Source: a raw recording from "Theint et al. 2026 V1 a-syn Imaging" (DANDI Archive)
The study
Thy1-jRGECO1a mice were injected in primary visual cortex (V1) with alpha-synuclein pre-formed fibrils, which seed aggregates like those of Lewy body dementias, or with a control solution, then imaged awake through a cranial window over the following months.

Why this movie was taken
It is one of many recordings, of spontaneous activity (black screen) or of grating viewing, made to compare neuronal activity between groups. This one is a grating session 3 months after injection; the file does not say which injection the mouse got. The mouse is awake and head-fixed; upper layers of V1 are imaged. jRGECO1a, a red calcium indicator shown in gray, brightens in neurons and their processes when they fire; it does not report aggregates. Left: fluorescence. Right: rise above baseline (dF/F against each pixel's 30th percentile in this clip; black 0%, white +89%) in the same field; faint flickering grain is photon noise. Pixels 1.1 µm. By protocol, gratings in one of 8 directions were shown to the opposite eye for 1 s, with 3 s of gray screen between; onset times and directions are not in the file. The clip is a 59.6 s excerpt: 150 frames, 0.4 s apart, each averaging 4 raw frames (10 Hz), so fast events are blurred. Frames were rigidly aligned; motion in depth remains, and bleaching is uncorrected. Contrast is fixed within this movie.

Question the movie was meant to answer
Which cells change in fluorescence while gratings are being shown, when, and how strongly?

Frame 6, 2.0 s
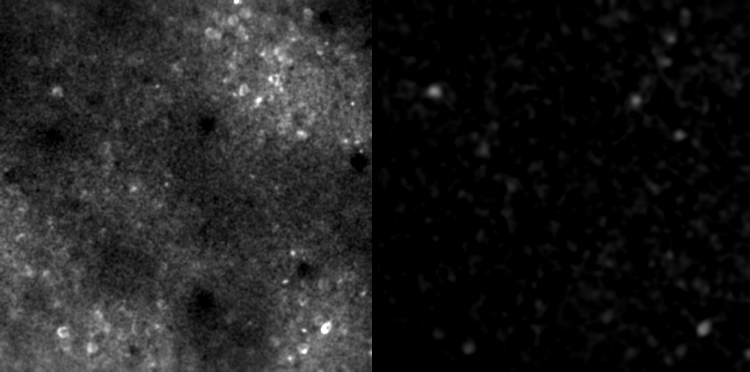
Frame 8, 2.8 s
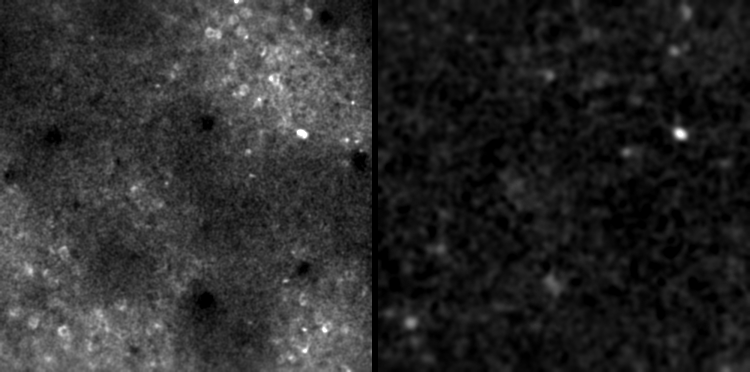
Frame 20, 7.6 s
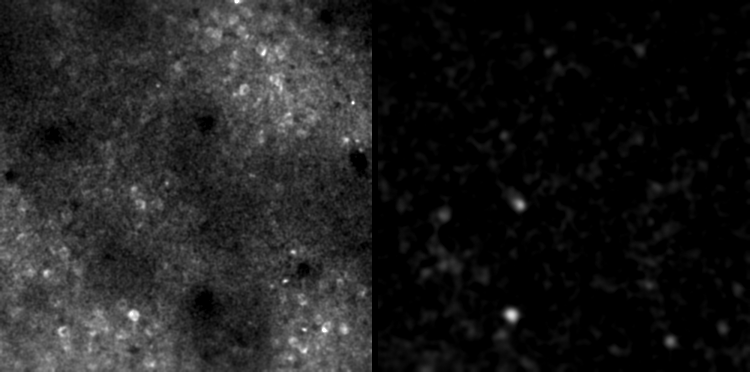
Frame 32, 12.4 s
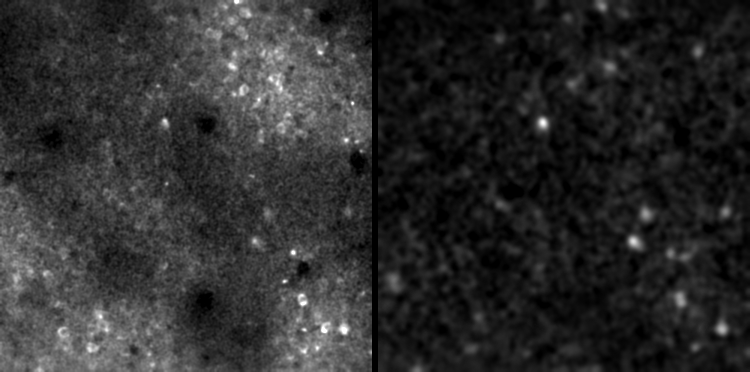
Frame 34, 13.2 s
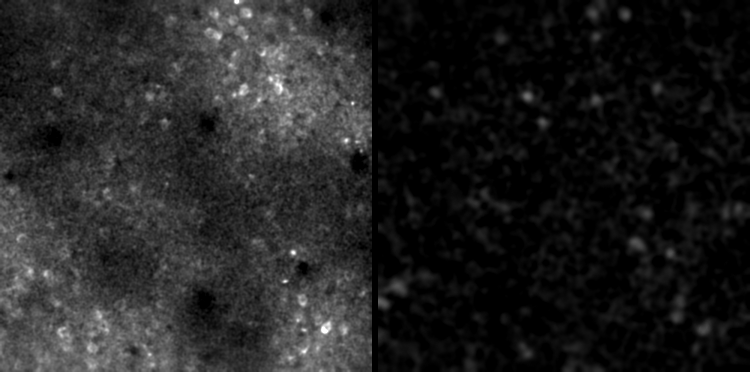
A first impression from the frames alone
Close neighbours fire in opposite halves of the grating cycle. The first neuron bursts at about 15.6, 19.6, 23.6, 26.8-27.2, 31.6, 35.6, 47.6, 51.2-51.6 and 59.6 s, mostly near 3.6 s of the 4 s cycle. The second bursts at about 1.6, 16.8-17.2, 29.2, 33.6, 41.2-41.6 and 48.8-49.6 s, near 0.8-1.6 s. The summary gives their preferred phases; what stands out is that they lie so close together and almost never fire in the same frame. A third site about 45 µm to the left (20.4, 23.6, 36.0, 47.6, 59.6 s) keeps the first neuron's phase. Mouse V1 is known for intermingled direction preferences. Inference: response time within the trial may be intermingled in the same way, as ON versus OFF or early versus late cells.

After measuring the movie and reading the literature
Two neighbouring neurons answer gratings at different times
Two nerve cells about 26 µm apart in a mouse's visual cortex fired about two seconds apart in a repeating four-second visual stimulus, a difference no more common among close neighbours than among any stimulus-locked cells in the field.

The decisive tests cannot be run: stimulus onset, direction, grating duration and behaviour are absent. So the cause of the timing difference is untested, and the one distance test available gave conflicting answers.

What is seen is one pair of neurons, 26 µm apart, in 15 cycles. Both cell bodies brighten by 40-110% while the field changes within about 10%. Both are locked to 4.0 s (p<0.001 against jitter within trials), at 3.48 and 1.37 s, a lag of 1.90 s (CI 1.64-2.17); a third cell keeps the first's phase. Against this, the reader omitted four off-phase bursts of the first cell, which is also silent until 15.6 s. Never firing together adds little: zero shared frames against 0.87 expected from phase alone (p=0.35).

Excerpting and averaging could matter, since 4 s is exactly ten averaged frames. Yet identically processed spontaneous movies show no excess (0 of 3), and grating movies do (3 of 3: 60 of 224, 15 of 160 and 81 of 247 sites). Averaging makes timing coarse (0.4 s), and the short excerpt limits phases to 6-14 events per cell. Neither could create separate bursts in two distinct somata. Annulus subtraction did create false opposition in the closest pairs, but the chosen cells are near baseline at each other's peaks.

Nearness is not what makes the pair opposite: 15 of 92 locked pairs at 20-35 µm differ by at least 1.7 s, against 786 of 5,115 overall. Whether delay is organised in space is open. Raw traces make cells 20-100 µm apart more alike (p=0.002), perhaps through shared neuropil; remote-background traces make those at 20-35 µm less alike (p=0.027), perhaps through subtraction. Weak clustering would often be missed (45 of 150 simulated cases detected).

Different directions at one delay cannot explain a shift within a fixed cycle (logic), although a direction-dependent delay could. Onset versus offset is plausible: the first cell peaked 1.2-2.4 s before 4 of 6 large bursts of the second. In the same mouse's spontaneous movie the pair is uncorrelated (r=0.11), which gives no support to direct inhibition.

The source paper could not be read. The nearest paper opened maps ON and OFF cells in mouse V1 and finds domains with local mixing (PMC9072422); weakly clustered, locally diverse tuning is also known (PMC4974656). What is left as new is one more pair, in grating time. A sound observation of an ordinary kind.

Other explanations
1. Different preferred directions at one common delay: about 5%. With a fixed 4 s cycle, direction chooses the trial, not time modulo 4 s (logic). A exceeds 0.35 in 11 of 11 ten-frame windows from 14.4 s, but in 0 of 3 before that, so broad tuning is not shown for the whole clip. Direction-dependent delay is untested, as directions are missing.

2. ROI bleed-through or subtraction producing antiphase: rejected for this pair. B is -0.06 to 0.16 at A peaks, A -0.09 to 0.07 at B peaks; raw traces show the same bursts. The artefact is real for closer pairs: with a close annulus, 8-20 µm pairs looked opposite (1.46 and 1.39 s, null about 1.0, n=11 and 18) but not with raw traces or a remote background.

3. Motion, focus or light leak: <5%; single somata rise 40-110% while the field changes within about 10%. Depth motion is uncorrected.

4. Chance phases: unlikely for locking (p<0.001), but the pair was picked by eye and phase rests on 6-14 events per cell.

5. Direct inhibition between them: about 5%. Spontaneous r=0.11, and exclusion beyond phase is marginal (p=0.04 and 0.35). A was little active there, so weak test.

6. Stimulus-linked running or pupil change: untested, no behavioural data.

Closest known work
Nearest opened: PMC9072422 (passages), ON/OFF domains in mouse V1. Same: two-photon maps of cells dominated by onset or offset of light, with ON and OFF cells mostly within 50 µm of a target cell. Differs: ON/OFF from receptive-field mapping, and clustering into domains is its finding. Left as new here: only one pair's timing difference in a grating cycle.

PMC4974656 (passages): tuning similarity falls with distance, length constant about 40 µm, with substantial local diversity. Differs: orientation and spatial frequency, not time.

PMC4537103 (passages): awake V1 cells respond early and again late (lasting about 2 s) after a grating flash. Differs: brief flashes, late LFP activity not evident beyond 200 ms flashes; no neighbour comparison in the passages read.

PMC5519560 (passages): grating-driven neuropil; nothing on neighbour phase found. PMC12324519: tried, unavailable.

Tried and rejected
Antiphase among 8-20 µm neighbours: made by the close annulus.
'No dependence on distance': withdrawn, since raw and background-subtracted tests disagree and power is limited.
Recovering grating onset from whole-field brightness (flat within noise) or population rise counts (passes the 95% null only in the main movie at one of three thresholds): inconclusive.
Exclusion beyond phase: marginal.
Pair in the spontaneous movie after a 5 px shift: r=0.11, 4 s power A 0.24, B 2.1.
Not possible: test by stimulus onset, direction, grating duration or behaviour; full 1500-frame session. All five other movies were opened. Sites were detected automatically and not all are proven somata.

